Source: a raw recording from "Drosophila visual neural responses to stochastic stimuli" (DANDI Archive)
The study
The authors image neurons of the motion-detection circuit in the optic lobe of living fruit flies during visual stimulation. They alter ion channel expression in single cell types to ask how input timing relates to the speed tuning of motion detection. Tm3 neurons are excitatory medulla inputs to T4, the direction-selective cells for light edges.

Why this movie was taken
It is one of many recordings collected to measure visual responses of circuit neurons in control and manipulated flies. This is a control female (Tm3_GC6f) with no manipulation listed. The single grey panel shows two-photon fluorescence (930 nm excitation) of GCaMP6f in Tm3, brighter when calcium rises. The clip runs from 0 to 59.69 s in 195 frames, each averaging 4 raw frames (raw frames 317-1096 of 10105), so fast changes are blurred. Times assume 13 Hz; the series header says 3 Hz, taken to be an error. The stored frames appear already motion-corrected, so black margins and jumps can occur. There is 1 px smoothing, one fixed contrast and no bleaching correction. Horizontal stripes or uniform flicker are probably stray stimulus light. Scale and orientation are unknown. The stimulus shown during this clip is not stored, and the excerpt was not chosen for its content, so it may be uneventful.

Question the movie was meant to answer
How does calcium in Tm3 neurons of a control fly behave over time during a visual-stimulus session?

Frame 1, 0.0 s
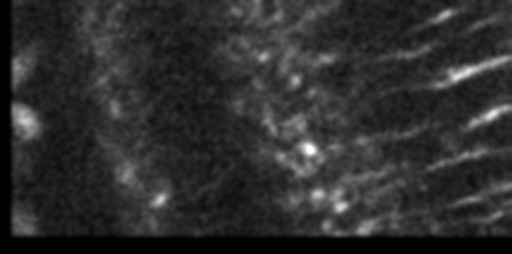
Tm3 neurons carry news of brightening through the fly's optic lobe. From other work, each has a cell body outside the medulla, arbors in its outer and inner layers, and an axon running on to the lobula. L1, which depolarises to darkening and releases inhibitory glutamate, lets Tm3 depolarise when light increases. Calcium then enters through voltage-gated channels, and cholinergic Tm3 synapses in layer M10 excite T4. T4 compares this fast input with differently timed ones to compute direction, so the recording asks how Tm3 calcium follows visual input with its normal channels intact.

The layout here fits that anatomy, though orientation is unknown: rounded profiles at one edge are probably cell bodies, the faint band beside them outer-medulla arbors, and the denser band of puncta across a dark gap the inner arbors, probably M9/M10. Roughly parallel fibres beyond are probably axons heading to the lobula.

The Tm3 population holds measurable GCaMP6f signal everywhere, but unevenly: a few varicosities and axon segments far outshine their neighbours. Those may be active release sites, or simply places with more sensor or better focus. One frame cannot separate resting calcium from a response, so this serves as the reference, with no stimulus state known.

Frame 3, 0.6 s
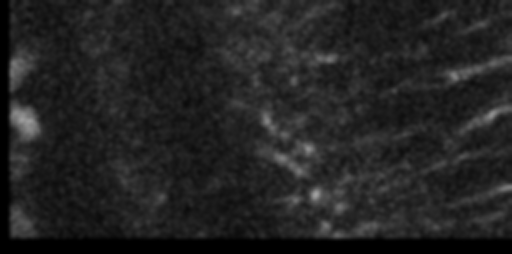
Tm3 neurites are losing calcium together, as expected when a shared depolarisation ends. GCaMP6f signal falls steeply by 0.3 s and further by 0.6 s: the probable outer-medulla arbors lose about 70% of their signal and almost fade into background, the brightest inner varicosity loses most of its excess, and axons dim. The cell bodies lose only about a sixth, which argues against bleaching or a drop in laser power as the main cause. In fly neurons, a thin neurite often isolates the soma from arbor signals, which would make its calcium smaller or slower.

Probably voltage-gated channels are closing while pumps and buffers clear calcium, perhaps because inhibition of Tm3 is returning; the stimulus is unknown. The fall is about as fast as GCaMP6f unbinds calcium, so voltage could have dropped sooner. One inner punctum and an oblique neurite segment fade much less and then hold, perhaps from higher resting calcium, more sensor, or a response that differs from their neighbours'.

The first frame was thus probably an elevated state rather than a resting reference.

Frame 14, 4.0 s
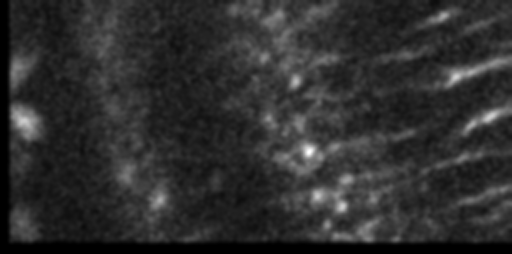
The Tm3 population takes up calcium again, in an activation that spreads through whole neurons. After a low at 1.5 s, axons and inner arbors begin to brighten by 1.8 s, both arbor bands and the axons rise sharply together by 2.2 s, and they hold a nearly flat level to 3.7 s before falling part of the way at 4.0 s. Neurite depolarisation opening voltage-gated channels is the likely cause, with entry then balancing clearance. Inner varicosities gain most, and calcium there would drive release onto T4. Once the falling background is allowed for, the cell bodies rise too, by roughly a third, but gradually and with their maximum near 3.7 s, as if somatic calcium builds slowly.

The even background is low from 1.8 to 3.7 s and returns at 4.0 s, so calcium in most neurites is high while it is low. In other work Tm3 calcium rises to light ON [PMC6845231]. If the background is stray stimulus light, these columns may see the opposite change, or the light may reach them mainly through an antagonistic surround; their actual input is unknown.

The oblique inner segments and one nearby varicosity do the reverse, dimming as the background drops and recovering as it returns. This may be an opposite-sign response in a few neurites, although a depth shift could also do it.

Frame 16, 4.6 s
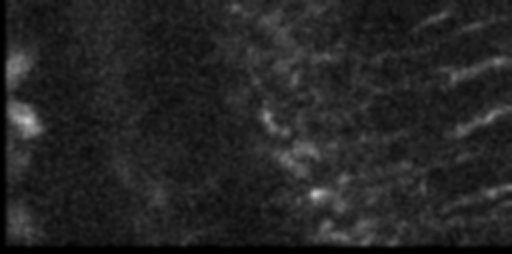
Tm3 neurites finish clearing the calcium they took up from about 2 s, so the partial decline becomes a near-complete one. The outer-medulla arbors are clearly dimmer by 4.3 s and almost merge with background by 4.6 s. The brightest inner varicosity has already lost much of its peak by 4.3 s, and the axons lose about half their signal, including the far segments. The cell bodies lose only about a tenth, so this again looks like neurite repolarisation: voltage-gated channels close, and buffers and pumps catch up. Release onto T4 would probably fall too.

The oblique inner segments and one inner varicosity hold their signal while everything around them fades, and the background stays raised. The brain drifts slightly in plane, but a change of focus would not be expected to spare just these neurites and the cell bodies. They may belong to cells driven by the opposite change in light, which would also explain why they dimmed during the activation.

A second rise and fall suggests repeated drive, though two cycles do not establish a rhythm.

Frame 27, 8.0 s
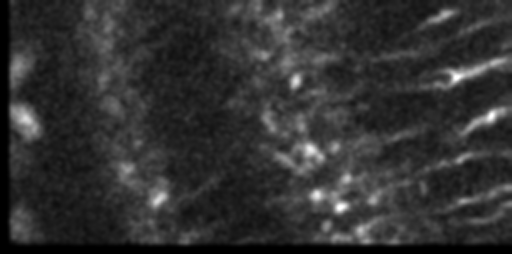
Tm3 neurons go through a second full activation, a close repeat of the last one in length and shape. Neurite GCaMP6f stays low to 5.5 s, begins to recover in axons and inner arbors by 5.8 s, then climbs steeply through both arbor bands by 6.2 s. It stays high from about 6.8 to 7.7 s and has eased only slightly in the outer arbors by 8.0 s. Sustained depolarisation, with calcium entry through voltage-gated channels balancing clearance, probably holds this level for about two seconds, and transmitter release onto T4 would be favoured meanwhile. The cell bodies follow more gradually, rising by about half between 5.5 and 8.0 s, which fits slow somatic calcium rather than a silent soma.

The oblique segments and one inner varicosity fade as their neighbours brighten and return at 8.0 s, again in step with the background and opposite to the rest. The slow in-plane drift of the brain does not follow these switches. That favours an opposite-sign response in a minority of neurites over alternating depth, and removes any need for higher resting calcium there.

The background drops just before the rise and returns at 8.0 s, as in the previous cycle. This supports stimulus-locked drive, but the light these columns see is unknown.

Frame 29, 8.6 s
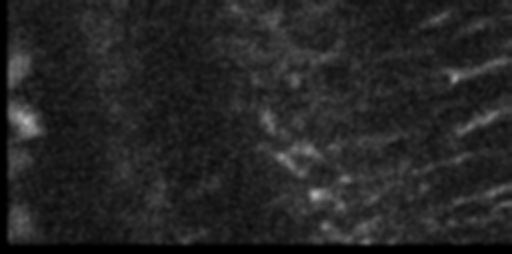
Tm3 neurites clear the calcium they held through the second activation, and they do so abruptly. GCaMP6f signal drops steeply by 8.3 s in both arbor bands and along the axons, then further by 8.6 s, when the outer-medulla arbors nearly merge with background. The cell bodies lose about a sixth over the same time. A level hold followed by a sudden fall suggests that drive onto Tm3 was withdrawn or inhibition arrived, closing voltage-gated channels while pumps and buffers cleared the calcium. Release onto T4 would probably fall too.

The oblique inner segments stay visible throughout, so depth changes probably explain little of this loss. One inner varicosity keeps most of its signal beside a neighbour that was about as bright at 8.0 s and loses nearly two thirds. That varicosity is the one that brightens when the background rises, so it probably follows the opposite change in drive rather than clearing calcium more slowly.

This third collapse follows the earlier ones by roughly 4 s each, each time just after the background rises. That strengthens the case for repeated, probably stimulus-locked drive, though the light sequence remains unknown.

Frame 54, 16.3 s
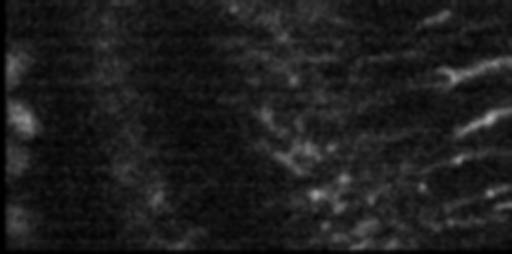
Tm3 neurons fire one more strong population-wide activation, then settle at a lower, nearly steady calcium level. Neurite GCaMP6f bottoms out at 9.5 s, rises sharply by 10.2 s, holds a flat maximum from 10.5 to 11.7 s, falls by 12.3 s and is low by 12.6 s. The cell bodies climb more slowly, by about 60%, to their maximum near 11.7 s and are still draining at 14 s, so somatic calcium probably follows the neurites with a lag.

From 12.6 to 16.3 s the arbors stay subdued, with only slight axon recovery, where the earlier cycle of about 4 s predicted another rise. Their level is two to three times higher than in the earlier troughs, so the neurons rest partly active rather than fully off. The background changes at the same moment, from two alternating levels to a steady one in between, with fine, evenly spaced stripes. The stripes recur about 180 times a second if the assumed frame rate is right, a rate within or beyond the 100-300 Hz limit reported for many insect photoreceptors [PMC9339910]. They probably come from the display's own light pulsing at a mid-grey level, so the fly may see an almost steady screen and Tm3 may idle between stimuli. A rapid-flicker stimulus or weaker contrast could also explain it.

The oblique inner segments dim during the activation and return as it ends, again opposite to their neighbours.

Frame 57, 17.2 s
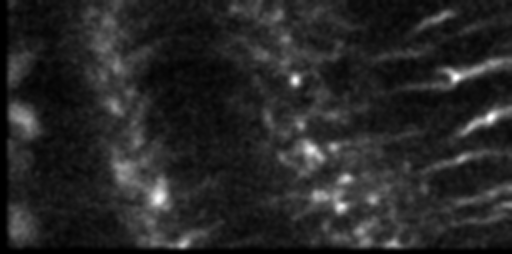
Tm3 neurons leave their subdued state and take up calcium again across the population. GCaMP6f signal barely changes at 16.6 s, rises in both arbor bands by 16.9 s and climbs further by 17.2 s. The outer-medulla arbors, where other work places much of Tm3's L1 input, go from nearly lost in background to clearly bright, one varicosity there most of all. Inner varicosities and axons brighten within the same few frames, too close together to show which compartment leads. The cell bodies have risen only slightly by 17.2 s, so rapid voltage-gated entry in the neurites remains the likely cause, and release onto T4 would be favoured.

This recovery weakens lasting adaptation as the reason for the quiet stretch. The fine striping disappears as calcium climbs, which fits a switch from a steady screen, or a very fast flicker, to a stimulus that drives these cells, though the light sequence remains unknown. The oblique inner segments and their companion varicosity no longer dim when the rest brighten; they rise modestly instead. The new stimulus may therefore drive both groups of neurites, and a simple swap of focal depth would not be expected to brighten both together.

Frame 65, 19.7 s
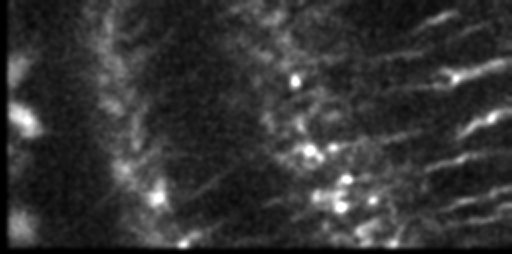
Tm3 neurites hold the calcium they gained, so the activation becomes a plateau of about 2.5 s. The outer-medulla arbors rise a little more by 18.5-18.8 s, dip modestly at 19.4 s and recover at 19.7 s, while inner varicosities and axons do much the same, with no collapse like those that ended earlier activations. The outer arbors reach a level well above the earlier peaks. Voltage-gated entry in the neurites is probably roughly balancing pumps and buffers, which would keep favouring release onto T4. The background now varies unevenly from frame to frame without fine stripes, so changing light that drives Tm3 repeatedly, merged by GCaMP6f and frame averaging, could sustain this plateau. The stimulus remains unknown.

Several inner varicosities and the outer arbors brighten together at 19.7 s, so this is more likely a small shared fluctuation in drive than a change in depth.

The cell bodies climb steadily, by about 70% since 17.2 s, and are still rising when the neurites have levelled off. As in the earlier cycles, slow somatic calcium entry would produce this, though movement bringing more of each soma into focus could add to it.

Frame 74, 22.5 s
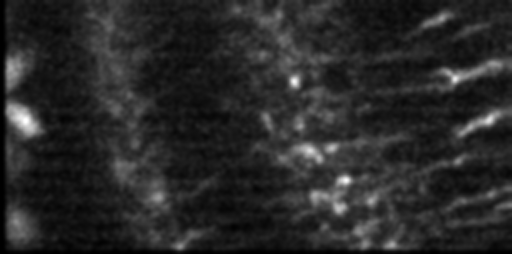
Tm3 neurites hold their plateau for about two more seconds, then lose calcium together, ending an activation of about 5 s. The outer-medulla arbors and main inner varicosities stay bright through 21.5 s, when the brightest varicosities peak, then drop clearly by 22.2 s and further by 22.5 s, with nearby axon stretches dimming too. Depolarising drive has probably weakened, so voltage-gated channels close while pumps and buffers clear the calcium, which would reduce release onto T4.

The cell bodies keep rising to a maximum at 21.5 s and have lost only about a tenth by 22.5 s, while the neurites have lost over a third. This fits somatic calcium that follows neurite activity slowly in both directions.

Fine striping returns as calcium declines, just as it accompanied the earlier quiet stretch, and the background settles toward the same intermediate level. This repeat supports a link between Tm3 calcium and a changing stimulus, probably a return to a steady grey screen or to light too fast to follow, without proving it.

The arbors and inner varicosities dip briefly together at 20.6-20.9 s, probably a short lapse in drive. One inner varicosity outlasts its neighbours at 22.5 s, perhaps through slower clearance or more sensor.

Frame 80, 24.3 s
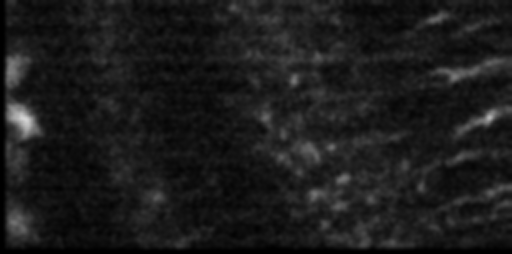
Tm3 neurites keep losing calcium, but more gradually than in the earlier collapses. GCaMP6f signal sinks smoothly through both arbor bands from 22.5 to 24.3 s, fast at first and then more slowly, until the outer-medulla arbors nearly merge with background. An apparent pause near 24.0 s comes from a brighter background in that frame rather than from the neurons. GCaMP6f's own decay is probably too fast to account for nearly two seconds of decline, so calcium entry is more likely dwindling, or a larger load from the long plateau takes longer to clear. Release onto T4 would probably taper too.

The cell bodies lose only about a sixth over this time, which argues against a general loss of fluorescence. The far axon segments lose roughly a third and settle well above the level they reached in the earliest troughs, so the neurons probably again rest partly active. The inner varicosities that outlasted their neighbours now fade as well, so their persistence was only temporary.

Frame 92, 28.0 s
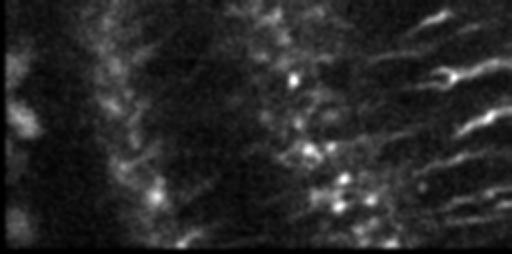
Tm3 neurons stay near their calcium floor for about 2.5 s more, then switch back into a strong activation. Both arbor bands remain dim from 24.3 to 26.8 s, with only a slight, passing axon recovery at 25.5 s, so any remaining drive adds little calcium. Inner varicosities and axons are already brighter at 27.1 s, the outer-medulla arbors join them by 27.4 s, and all climb further by 28.0 s.

The inner side is thus ahead of most of the outer arbors by about one frame here. That could reflect strong calcium entry at output sites or neurites that respond to the first change in light, but frame averaging is too coarse to order the compartments firmly. Release onto T4 would be favoured again.

The cell bodies lose more than a third of their signal between 24.3 and 26.8 s, long after the neurites reached their floor, and turn upward again only by 27.7-28.0 s, after the arbors. Slow somatic calcium fits this lag in both directions. Fine striping persists through the low and disappears as calcium climbs, as at 17 s, strengthening the link to a stimulus change.

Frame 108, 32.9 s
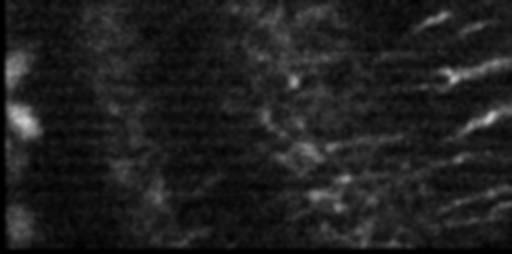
Tm3 neurites hold another calcium plateau, then lose it quickly and together. GCaMP6f signal in both arbor bands stays high from 28.0 to 31.7 s, with a brief shared dip at 29.5 s and inner varicosities at or near their brightest at 30.5-31.1 s. It drops by 32.0 s and further by 32.9 s, when the outer-medulla arbors are nearly lost and most inner varicosities give up their excess. Voltage-gated entry probably matched clearance until drive fell, so release onto T4 would fade too.

This activation lasts about 5 s, and its onset and end follow the previous ones by roughly 10 s. The background varies unevenly during the plateau and returns to a steady level with fine stripes as calcium falls. Alternating epochs of about 5 s now look likely, a varying stimulus and then perhaps a steady screen, though their content is unknown.

The cell bodies climb through the whole plateau to a maximum at 31.4 s and lose only a quarter by 32.9 s, while the outer arbors lose two thirds. This repeats the earlier plateau and favours slow somatic calcium accumulation, although recurrent movement remains possible.

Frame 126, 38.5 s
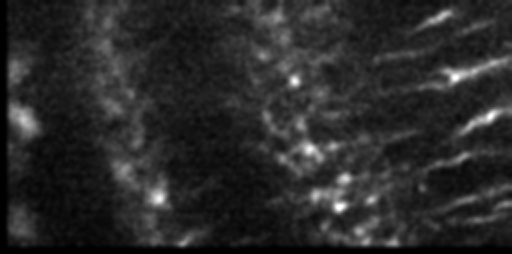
Tm3 neurons sink to their calcium floor and then re-enter a strong activation on the expected schedule. GCaMP6f signal in both arbor bands keeps falling slightly after 32.9 s and is lowest around 34.8-35.7 s, with the outer-medulla arbors nearly lost. It stays low to 36.9 s, then rises across arbors and axons in a single step at 37.2 s. The level hesitates, dips at 38.2 s and climbs again by 38.5 s, so drive during this onset is probably uneven. Depolarisation has probably reopened voltage-gated channels, favouring release onto T4.

This third onset again comes about 10 s after the last, and the fine striping vanishes with it, so alternating stimulus epochs now look very likely, though what they contain is unknown.

The inner varicosities and outer arbors brighten in the same frame this time, so no compartment consistently leads.

The cell bodies fade steadily from 32.9 s to about 36.6 s, long after the neurites reached their floor, and rise only a little by 38.5 s. That lag fits slow somatic calcium clearance, although movement could contribute.

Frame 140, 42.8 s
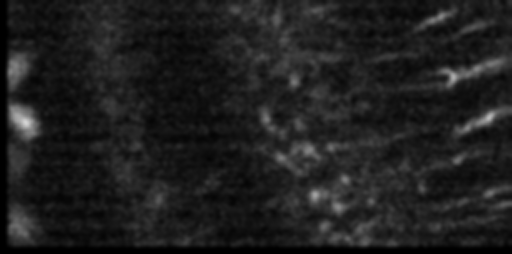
Tm3 neurites hold a third calcium plateau, recover from a brief lapse, then lose it. GCaMP6f signal stays high in both arbor bands from 38.8 to 40.9 s. It dips by roughly a quarter at 41.2 s, rebounds at 41.5 s to the strongest level of this activation in the outer arbors and main inner varicosities, then falls by 42.2 s and collapses by 42.8 s, when the outer-medulla arbors nearly vanish. Drive onto Tm3 probably faltered and returned before it was withdrawn, so release onto T4 would dip, recover and then fall.

The collapse again comes about 10 s after the last and clear striping returns with it, supporting alternating stimulus epochs. The dip and rebound come before the striping, so the stimulus probably varies within an epoch; a rebound this full argues against adaptation as the cause of the dip.

The cell bodies brighten through the plateau to a maximum at 41.5-41.8 s and have lost only about a sixth at 42.8 s. This third repeat favours slow somatic calcium accumulation, though stimulus-locked movement could mimic it. The oblique inner segments outlast neighbouring varicosities as the rest collapse, as they did in the first cycles.

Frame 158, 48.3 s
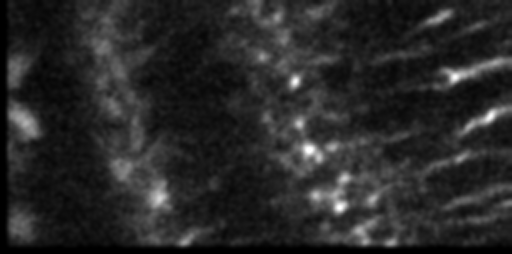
Tm3 neurons drain to their calcium floor once more, then enter a fourth long-cycle activation on schedule. GCaMP6f signal in the arbors sinks slowly to its lowest at 46.5 s, with the outer-medulla arbors almost lost. Inner varicosities and axons are already up at 47.1 s, when the outer arbors have only begun to rise; the outer arbors follow by 47.4 s, and all are higher by 48.3 s. Renewed depolarisation has probably reopened voltage-gated channels, favouring release onto T4. The main inner varicosities regain strong peaks, so repeated epochs have caused no obvious lasting adaptation.

The onset again comes about 10 s after the last, as the striping disappears, further supporting alternating stimulus epochs.

The cell bodies dim between 43.7 and 46.5 s and turn upward only by about 48 s, as expected if somatic calcium clears and builds slowly.

The oblique inner segments also brighten a little from 46.8 s amid much brighter varicosities, so depth alone is unlikely to explain the rise. One neighbouring varicosity gains less than the others at first, perhaps through weaker local calcium entry.

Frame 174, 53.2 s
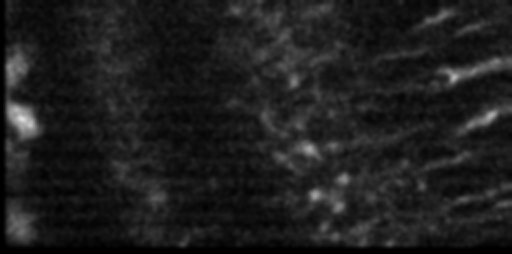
Tm3 neurites hold a fourth long calcium plateau, then lose most of it within about a second. GCaMP6f signal in both arbor bands stays high from 48.3 to 52.3 s, with inner varicosities strongest around 49.2-49.8 s, a shallow shared dip at 50.2-50.8 s and a second crest at 51.4 s. It weakens clearly at 52.6 s and has collapsed by 53.2 s, when the outer-medulla arbors nearly vanish. Voltage-gated entry probably kept pace with clearance until drive fell, so release onto T4 would decline too.

Striping is already present at 52.0 s, while arbors and varicosities are still high. Calcium lagging a stimulus change by about half a second fits this order, since channels must close and calcium clear before GCaMP6f dims. The end again comes about 10 s after the last.

The cell bodies brighten gradually to 52.3 s and have lost only about a seventh by 53.2 s, while the outer arbors lose over half. This fourth repeat favours slow somatic accumulation, though stimulus-locked movement remains possible. One inner varicosity keeps more signal than a formerly brighter neighbour; it is among the neurites that stayed bright through the earliest collapses, so its drive or clearance may differ.

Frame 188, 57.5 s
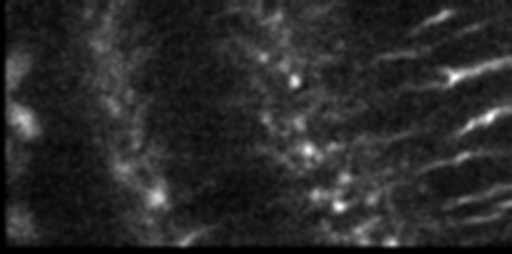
Tm3 neurons stay near their calcium floor for over three seconds, then begin a fifth long-cycle activation. GCaMP6f signal in both arbor bands is low from 53.8 to 56.9 s, with the outer-medulla arbors almost lost. The outer arbors, the inner varicosities and the axons all rise by 57.2 s and have brightened strongly by 57.5 s. A rise this steep and shared suggests that renewed depolarisation opened voltage-gated channels throughout the neurites, favouring release onto T4. The compartments rise too close together to show which leads.

Onset again comes about 10 s after the last. The striping weakens briefly around 56 s while calcium stays low, then returns and disappears only as calcium climbs at 57.2 s. It crosses tissue gaps that hold no labelled neurites, so it probably reports the stimulus rather than the neurons.

Some inner varicosities and the axons recover briefly at 55.1-55.4 s while the outer arbors gain little, perhaps through weak residual drive.

The cell bodies dim gradually to 56.3-56.9 s and rise by about a fifth at 57.5 s, far less than the neurites, consistent with slow somatic calcium.

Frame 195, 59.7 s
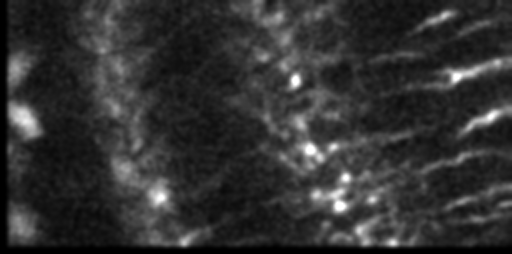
Tm3 neurites settle into a fifth long calcium plateau, and the clip ends before it collapses. GCaMP6f signal in the inner varicosities gains a little more by 58.2 s, and both arbor bands and the axons then stay high to 59.7 s, so voltage-gated entry probably again balances pumps and buffers and keeps favouring release onto T4. The outer-medulla arbors sag slightly at 59.1 s and recover, but the background dips in the same frame, so this need not be a pause in drive.

The cell bodies brighten from 57.5 to 59.7 s, after the steep neurite rise. That fits slow somatic calcium accumulation, although thin neurites crossing the gap between the bands also sharpen, so a small depth shift may contribute.

The inner varicosities reach strong levels again, so a minute of repeated epochs has not obviously exhausted these control Tm3 responses. Their roughly 10 s cycle is probably imposed by the stimulus, which remains unidentified.

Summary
Tm3 neurons carry brightening signals from the outer medulla to T4. From other work, L1 drives them through inhibitory glutamate, with further inhibition helping to make them ON-selective [PMC6845231], and their cholinergic synapses excite T4. Depolarisation opens voltage-gated channels, and pumps and buffers then clear the calcium.

Here, GCaMP6f signal rose and fell together in both probable arbor bands and in the axons. It was already elevated at 0 s and fell by 0.6 s. Three equal activations of about 2 s followed, from about 2, 6 and 10 s, with collapses by 4.6, 8.6 and 12.6 s. A subdued stretch lasted to 16.6 s; longer activations then began near 17, 27, 37, 47 and 57 s. The first four were held for roughly 5 s before falling around 22, 32, 42 and 52 s; the fifth was still high at the end. The cell bodies swung too, in every cycle, but lagged by about a second. Inner varicosities regained strong levels each time, so Tm3 probably kept sending T4 recurring excitation without obvious fatigue.

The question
The movie answers this partly. Control Tm3 neurites alternate between high and low calcium across the imaged population, first about every 4 s, then about every 10 s. The high frame at 59.7 s contrasts with the low frames at 8.6 and 42.8 s; 22.5 s catches a decline. Stepwise background changes, locked to calcium, make stimulus-driven activity very likely, and other control flies in this dataset show the same 10 s alternation.

The light sequence is missing, so ON preference, latency and speed tuning cannot be read. In the first 12 s most neurites are high while the background is low, the opposite of a simple ON response to that light. Frame averaging and GCaMP6f kinetics blur fast responses, and the times rest on an assumed frame rate. One control recording cannot show what manipulation changes.

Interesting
1. A few oblique inner neurites and one or two inner varicosities respond with the opposite sign in the first 12 s: bright when the background is high, dim when the rest are active (compare 6.8 and 8.6 s). Both groups are bright together in the later plateaus, so alternating depth is a poor explanation. They may serve columns that see the screen differently, or be another labelled cell type. The observation is firm, the cause uncertain. Mapping each column's receptive field, with single-cell labelling, would decide.

2. Cell bodies rise through each activation and reach half-rise or half-fall about 0.6 to 1.5 s after the neurites (for example 31.4-36.6 s). Somatic calcium may integrate slowly, electrically or chemically isolated from the arbors. Confidence is moderate to good, because all three bodies do it and the brightest keeps its shape, though movement could add. A calcium-insensitive red marker and volume imaging would test it.

3. Calcium is low, though above the earliest troughs, while the background is steady, intermediate and finely striped (12.6-16.6 s and near 22-27, 32-37, 42-47 and 52-57 s). The stripes recur about 180 times a second at the assumed frame rate, so this may be a grey screen between stimuli rather than flicker the fly can follow. The association is firm, the meaning uncertain. Recording the display with a photodiode, plus flicker sweeps at constant mean light, would settle it.

